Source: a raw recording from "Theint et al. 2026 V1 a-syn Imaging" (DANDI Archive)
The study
Thy1-jRGECO1a mice were injected in primary visual cortex (V1) with alpha-synuclein pre-formed fibrils, which seed aggregates, or a control solution, then imaged awake through a cranial window over the following months, to model cortical pathology in Lewy body dementia.

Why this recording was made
It is one of many, collected to compare spontaneous and visually evoked activity. Mouse 432, awake and head-fixed, 5 months after injection; the file does not say fibrils or control. Two-photon imaging, upper layers of V1, 200 µm deep. jRGECO1a brightens in neurons and their processes when they fire; aggregates are not reported. Left: fluorescence, fixed contrast. Right: dF/F of the same field against each pixel's 30th percentile, black 0% to white +67%, smoothed; faint flickering grain is photon noise. By protocol, gratings in one of 8 directions were shown to the opposite eye for 1 s, with 3 s gray between; onsets and directions are not in the file. 150 frames, 0.4 s apart (four 10 Hz frames averaged), 0 to 59.6 s, an excerpt of a longer recording. Stated pixel size 1.1 µm. Frames were aligned rigidly; motion in depth remains and bleaching is uncorrected. The view may be rotated or mirrored.

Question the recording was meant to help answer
How does cortical alpha-synuclein pathology affect spontaneous and visually evoked neuronal activity?

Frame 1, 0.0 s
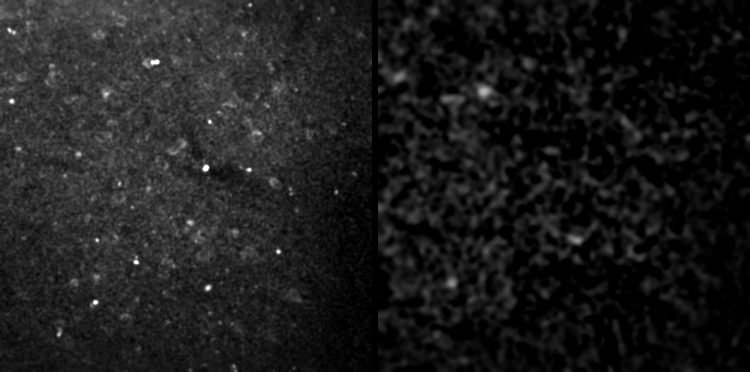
This is the upper cortex of V1 in an awake mouse, probably layer 2/3, where excitatory neurons receive visual input relayed from layer 4 and exchange it through dense local connections. Inhibitory interneurons, unlikely to be labelled by Thy1, normally keep firing sparse. When a neuron spikes, calcium enters through voltage-gated channels and binds jRGECO1a; the signal rises quickly but decays over several hundred milliseconds, so each frame reports recent firing rather than single spikes. In mouse V1 generally, many cells prefer particular grating directions, so successive stimuli should recruit different subsets. The experiment asks whether seeded alpha-synuclein alters this recruitment or the activity between stimuli, though this animal's treatment is unknown.

At this moment the network is mostly quiet. One soma is clearly above its baseline, a few others are weakly raised, including a ring-shaped cell, and most visible somata show no response. The rings are cell bodies whose nuclei largely exclude the indicator, set in a haze of fine dendrites and axons. The intense compact spots lack matching dF/F, so they are not firing now; they are probably lysosomal indicator deposits or autofluorescent lipofuscin, and cannot be read as synuclein aggregates. The dark branching streak is probably a blood vessel.

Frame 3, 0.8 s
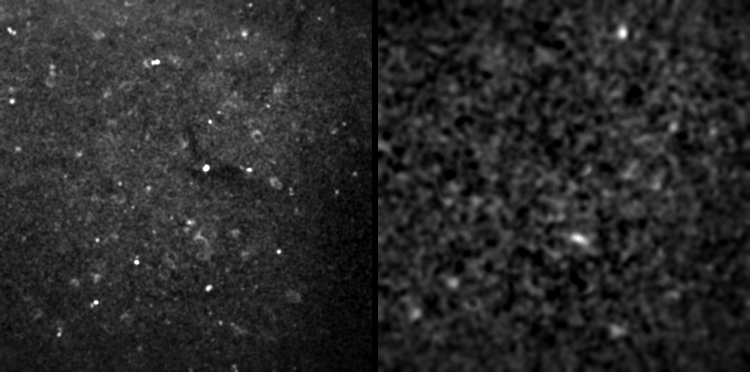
The active set turns over within a second while overall firing stays sparse. The neuron that led at the start has fallen back near baseline by 0.4 s, as expected when a brief burst ends; in Thy1-jRGECO1a mice the signal halves in about 110-180 ms (PMC6181368), so one frame is enough to lose most of it. Two other sites rise over successive frames: an elongated one beside the arc-shaped cell below the vessel, already faintly raised at the start, and a compact one near the upper edge, small enough to be a dendrite cut across or a soma's edge. A lower-left cell peaks at 0.4 s and subsides. These sites peak at different times, which suits scattered spontaneous firing, though the stimulus time is unknown and a shared drive with differing delays would also fit.

The fine haze of dendrites and axons also brightens across the whole field, by about 8% from 0 to 0.8 s. The compact deposits, which do not report calcium, hold their brightness and position within a few percent, so a change of focus is unlikely to explain it. Synchronous input to the processes is the better reading; whether it is visual or linked to arousal cannot be told yet.

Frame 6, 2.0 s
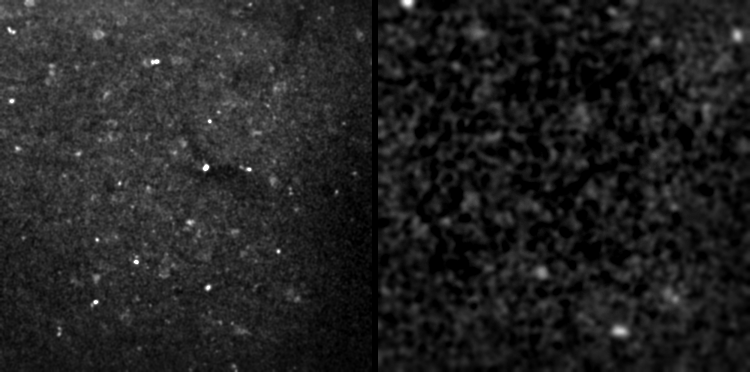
Firing passes to a new, scattered set of neurons that rise almost together. A ring-shaped soma to the left of the vessel's upper branch rises at 1.2 s, peaks at 1.6 s and is nearly back to baseline by 2.0 s. A lower-right ring cell follows a similar course, a soma below the arc-shaped cell appears at 1.6 s and then weakens, and a cell at the upper-left edge builds from 1.2 s and is strongest at 2.0 s. By then one cell near the bottom and one near the upper-right edge have joined. Four dispersed cells rising within about 0.4 s suggests a common drive, such as a grating or the response to its end, although a coincidence of spontaneous bursts cannot be excluded from one episode.

The compact upper site fades over two frames and the elongated site disappears within 0.4 s. Both are compatible with firing that has stopped, since this indicator loses most of its signal within one frame. The haze declines only slightly as these cells fire, so their signals are not simply the field brightening.

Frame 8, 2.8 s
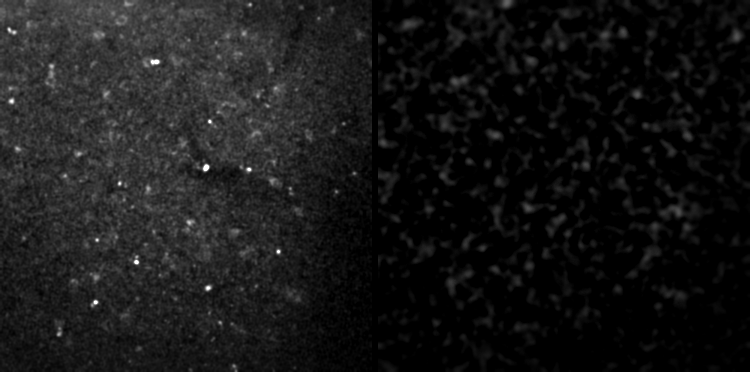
The network falls nearly silent: by 2.4 s the scattered cells active at 2.0 s have dropped close to baseline, and no clear new group replaces them by 2.8 s. The cell near the upper-right edge dims stepwise over both frames, probably because its spiking tails off. The soma near the bottom and the one at the upper-left edge fade almost completely in one frame, which spiking that simply stops would produce, given an indicator half-decay of 110-180 ms in these mice (PMC6181368).

The haze falls with them, by about 9% between 2.0 and 2.4 s across the whole field. The deposits do not dim or move to match, so this is probably a real, shared drop in the calcium of dendrites and axons rather than tissue leaving the focal plane. Weak excitatory drive, local inhibition or suppression following a stimulus could each cause such a pause; one quiet second says nothing about alpha-synuclein's effect.

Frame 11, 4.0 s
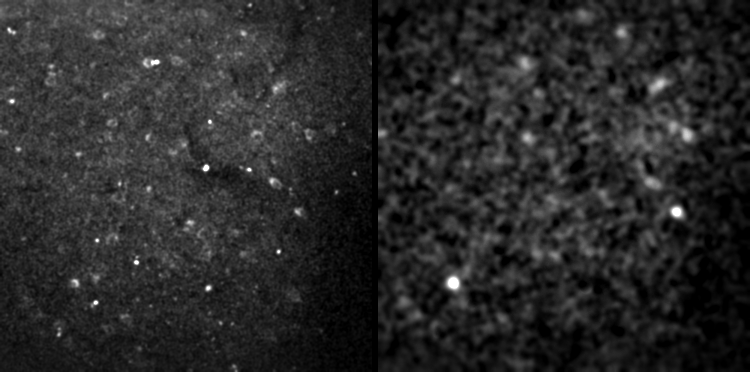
The network leaves its quiet second as two well-separated neurons begin firing strongly and keep their calcium high. The lower-left soma rises from near baseline within one frame at 3.2 s; a second, beyond the vessel's right end, joins at 3.6 s. Both remain bright at 4.0 s. Their dF/F reaches the display ceiling, so peak size is hidden. With an indicator this fast, the persistence means repeated or continued spiking rather than the tail of one brief event. Probably each receives enough excitation to overcome local inhibition while most neighbours stay near baseline.

Other cells join more weakly. The compact upper-edge site is raised throughout, and several upper-right cells and one beside the paired deposits have risen by 4.0 s. A grating could recruit such a sparse subset, and recruitment after a lull fits, but the staggered onsets fit spontaneous firing equally well.

The haze recovers across the field from 3.2 s, while the compact deposits keep their brightness. That makes returning shared input to dendrites and axons more likely than a depth shift, so the weaker cells are probably firing too.

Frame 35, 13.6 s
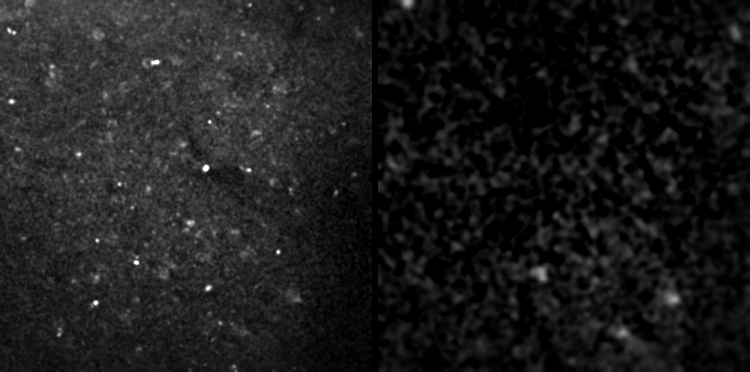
The network now shows a cycle: whole-field silence alternates with renewed firing about every 4 s. The haze collapses at 2.4, again at 6.4-7.2 and at 10.4-10.8 s, recovering between. The compact deposits do not follow it, so dendrites and axons are probably being driven and quieted together, as a repeating grating would do.

Somata follow the same cycle in two groups. The lower-left soma fires until about 5.6 s, roughly 2.4 s in all, and fires again from 7.6 to 8.8 s; the compact upper-edge site is raised at 8.0-8.8 and 11.6-12.8 s, while the haze is high. The ring cell left of the vessel's upper branch, the lower-right soma and the lower-central soma fire later in the cycle, near 5.6-6.0 and 9.2-9.6 s; at 13.2-13.6 s all three rise again, the ring cell weakly. Their earlier rise at 1.6 s fits the series. Firing while the haze is already falling makes these somatic responses hard to explain by a brightness shift.

Other cells take single turns: one beside the paired bright deposits and another near the vessel's right end at 11.6 and 12.0 s, and a different soma beside the vessel's upper branch at 13.2 s, gone by 13.6 s as a brief burst would be. These may be spontaneous or weakly driven.

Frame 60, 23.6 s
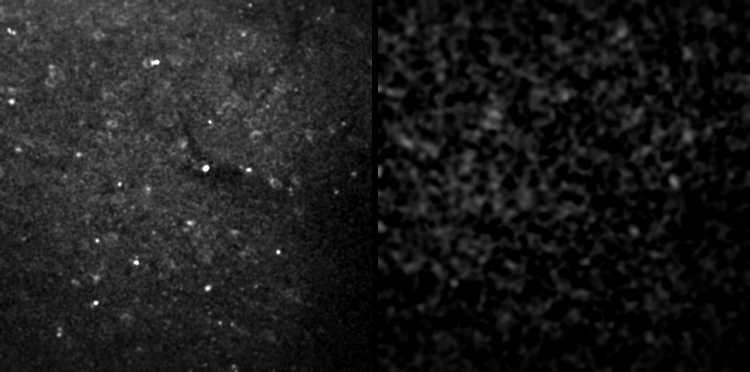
The network keeps cycling, with two conspicuous recruitments. After near silence at 14.4-15.2 s, the ring cell left of the vessel's upper branch fires its strongest burst so far, from 17.2 to 18.0 s. An upper-left ring-shaped soma and cells near the upper and right edges fire with it. The cell just above the ring cell stays low, so this looks like a selected subset rather than a general surge.

After another silence at 18.8-19.6 s, a tight trio of sites, probably neighbouring somata above the vessel, rises at 20.0 s and is still bright at 20.8 s. By then other cells across the upper field have joined and the haze reaches its highest level so far. The trio has faded by 21.2 s while an upper-left cell and one near the bottom are bright. The lower-central soma fires at 21.6-22.0 s as the field quiets, and by 23.6 s there are only weak, diffuse rises.

Shared onsets lasting about a second, returning on a 4 s cycle, are what gratings would give; different cells joining on different cycles would fit direction tuning. The haze rises and collapses with this cycle, while the deposits neither move nor dim, so it probably reflects synchronous input to dendrites and axons. The dark patch beside the paired deposits at 20.8 s lies over their constant brightness, which barely changes in proportion; it need not mean movement.

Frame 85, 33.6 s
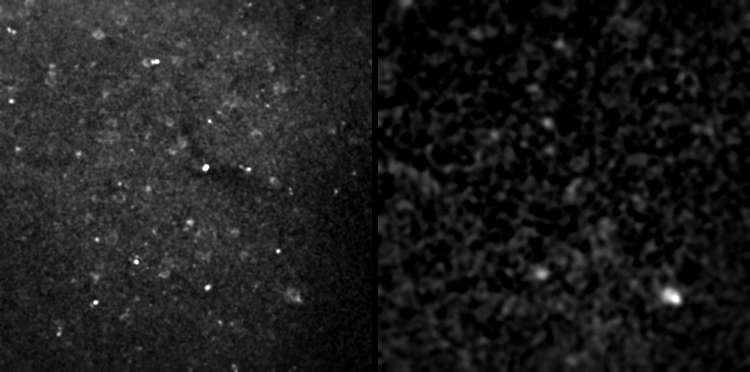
A selected group of neurons fires hard, goes quiet and is then partly re-recruited on the 4 s cycle. Two sites of the earlier trio fire again at 24.0-24.8 s, and the compact upper-edge site stays bright from 27.2 to 29.2 s. The lower-central and lower-right somata are raised at 25.6-26.0 s. From 29.2 to 30.0 s the lower-right soma and the ring cell left of the vessel are strongly active, with the lower-central soma weaker. The upper-left ring-shaped soma and the cells near the upper and right edges fire with the ring cell, as they did at 17.6-18.0 s. All are near baseline by 31.2 s. At 33.6 s the lower-right and lower-central cells rise again, the lower-right at full strength, but the ring cell stays near baseline. A different soma, beside the vessel's upper branch, peaks at 33.2 s and is already fading.

Three successive episodes at 4 s spacing match the grating protocol, and the partial reshuffle would fit cells with different direction tuning. The same partners returning with the ring cell suggests they share a preferred stimulus or common input.

The haze peaks at 29.2 s and is about 21% lower by 30.8 s. The deposits hold steady, so this is probably a real quieting of dendrites and axons. The somatic responses are firmer still, because they brighten as the haze falls.

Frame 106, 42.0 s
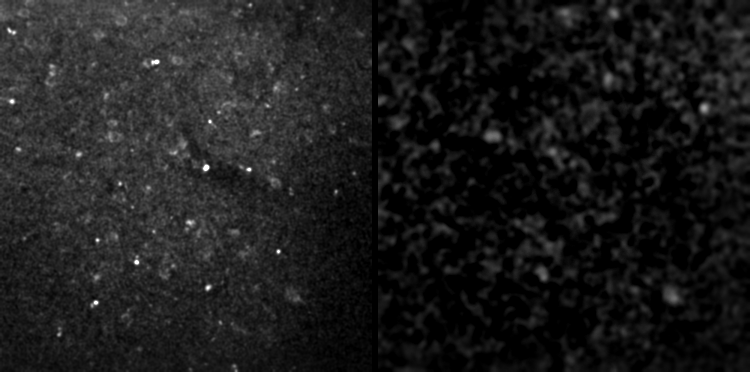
The network is driven on a repeating cycle, with other firing between. At 35.2-36.0 s, as the haze returns, the compact upper-edge site, the lower-left soma and several others are active. A ring-shaped soma left of the vessel's upper branch then fires at 37.2-38.0 s with the lower-central cell and the lower-right soma, strongest at 37.6 s. The same three rise again at 41.6 s and are weak by 42.0 s. With the episodes near 30 and 33.6 s, the lower cells have recurred at about 4 s spacing, as a grating cycle would produce. Their varying strength would fit direction tuning or adaptation.

Between these times, the soma immediately above that ring cell fires from 39.6 s until about 41.2 s while the ring cell itself stays low, so these neighbours probably receive different input. A bottom cell is bright at 39.2 and 39.6 s, then a far-right soma at 40.8 and 41.2 s. This staggered firing could be spontaneous, but it falls in the part of the cycle when the haze is also rising, so a driven component cannot be excluded.

The haze peaks sharply at 40.8 s and is back near its middle level by 42.0 s, while the deposits stay constant. Shared input to dendrites and axons explains this better than a depth shift.

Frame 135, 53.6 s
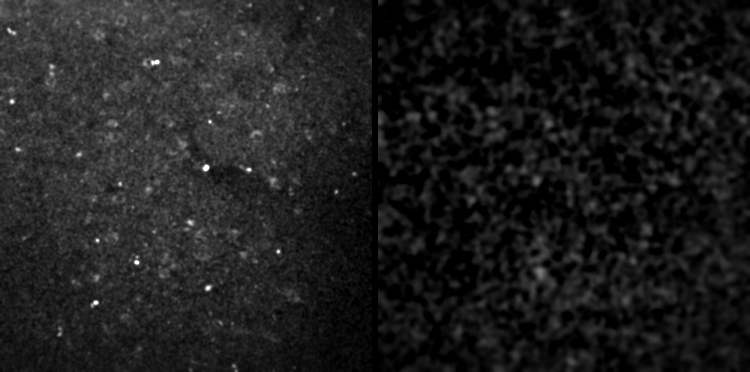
The network recruits the ring cell left of the vessel's upper branch much more strongly than at 42.0 s. The far-right soma, the cell above the ring cell and a soma beside the vessel take brief turns between 44.0 and 48.4 s. The ring cell then rises at 49.2 s with the upper-left ring-shaped soma, and both stay bright at 50.0 s as the haze drops, which favours real firing. Cells near the upper and right edges join at 50.0 s, the same partners that fired with it at 17.6-18.0 and 29.6-30.0 s. A group returning intact after 3 and 5 cycles suggests neurons that share a preferred stimulus. The lower-central soma fires at 46.0, 50.0 and, weakly at first, 53.6 s, holding the 4 s rhythm; the lower-right soma does not rejoin.

At 51.2 s the neighbour immediately above the ring cell leads instead, strengthening the case for partly separate inputs. A far-right soma fires at 51.6 s, weakens, then is strongest at 52.4-52.8 s, when several upper-right cells join. Most other activity is near baseline by 53.6 s.

The near-total loss of the ring cell's signal between 50.0 and 50.4 s fits spiking that stops, given this indicator's fast decay. The sharp haze peak at 52.8 s comes at the same point in the cycle as earlier ones, so shared drive explains it better than movement.

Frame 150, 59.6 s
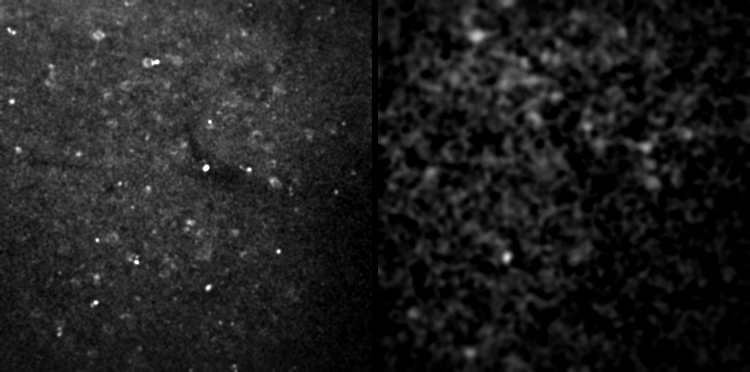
The network recruits one of its broadest sets of active cells, falls almost silent, and restarts on the same cycle. The ring-shaped soma beside the paired deposits and an upper-left soma are strongly active at 55.6 and 56.0 s, with the far-right soma and one near the vessel's right end. The first two are near baseline by 56.8 s, when the far-right soma and a bottom cell lead. A soma left of the vessel takes over at 57.2 s. This sequence could be separate bursts passing among cells, or cells with different delays after a shared drive.

The lower-central soma fires at 54.0 s and again at 57.6-58.0 s, each time as the haze falls. With 50.0 s, this continues the 4 s rhythm and supports visual drive.

The haze is near its minimum from 58.4 to 59.2 s and returns across the field at 59.6 s, as it has after each earlier silence; the deposits do not move, so this is probably the next wave of shared input. A small site beside a lower-left deposit flares at 55.2-56.0 s and again at 59.6 s. The deposit itself stays fixed and equally bright while a separate spot appears next to it, so this is probably a small neuronal profile firing. This turnover alone cannot reveal alpha-synuclein's effect.

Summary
Upper-layer V1 neurons fire sparsely because excitatory input must overcome local inhibition, and jRGECO1a reports recent spiking as calcium rises and is cleared. Here that sparse firing is paced. The haze of dendrites and axons rises and falls by about 17% every 4.0 s through all 15 cycles, the period of the grating protocol, and this rhythm carries some 60% of its variance. Calcium-insensitive deposits hold their brightness within about 2% over the cycle and do not move, and the haze change scales with local brightness. So depth shifts, laser drift and stray monitor light are poor explanations; visually driven input is the likely one. Strong, reliable neuropil responses to gratings are known in mouse layer 2/3 (PMC5519560).

Somata follow in two groups. A compact upper-edge site and the lower-left and far-right somata tend to fire while the haze is rising or high. The ring cell left of the vessel's upper branch, the lower-right soma and the lower-central soma fire about 0.5-1.2 s after the haze peak, before a near-silent second. The lower-central soma fires on every cycle; the ring cell on most, most strongly near 18, 30 and 50 s. Other cells, including the ring cell's immediate neighbour, show no clear lock.

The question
This movie does not answer how alpha-synuclein alters activity. The animal's treatment is unknown, aggregates are not reported, and there is no baseline session or stimulus log.

It does partly answer the prior question of whether visual drive is present. About half of 128 active sites are locked to 4 s (about one expected by chance), against none of 200 in a black-screen recording of the same mouse at 2 months. A shallower grating recording of this mouse at 5 months has the same rhythm, peaking at the same delay modulo 4 s from its start. At five months this patch therefore very probably retains visual drive in cells and processes; whether it is normal, weakened or exaggerated cannot be judged. Firing off the rhythm, such as the neighbour's at 39.6-41.2 s, may be spontaneous, but gray-screen and evoked activity cannot be separated cleanly without onsets.

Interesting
1. The ring cell and two cells near the upper and right edges vary together from cycle to cycle (correlations 0.7-0.9), with joint bursts near 18, 30 and 50 s. Shared direction preference would explain this, as would common input or arousal. The late group's pattern tends to repeat after 8 cycles, as a fixed sequence of 8 directions might produce, but this is tentative on under two repeats. Align many trials to logged directions, running and pupil size.

2. The ring cell's immediate neighbour fires irregularly, including at 39.6-41.2 and 51.2 s, with no significant lock. They probably receive partly different inputs, as in mouse V1's intermixed tuning, but the neighbour could prefer rare stimuli. Moderate confidence. Map both cells' tuning and measure their correlation in darkness.

3. The late group fires as the haze falls, and a near-silence then follows in almost every cycle. The early group could be responding to the grating and the late one to its end or to a rebound, as awake mouse V1 shows late responses after brief gratings (PMC4537103); or the late group could carry the grating response, with suppression after it. The two-phase order is clear, its cause uncertain. Logged onsets and gratings of different durations would decide: offset responses should shift with duration.

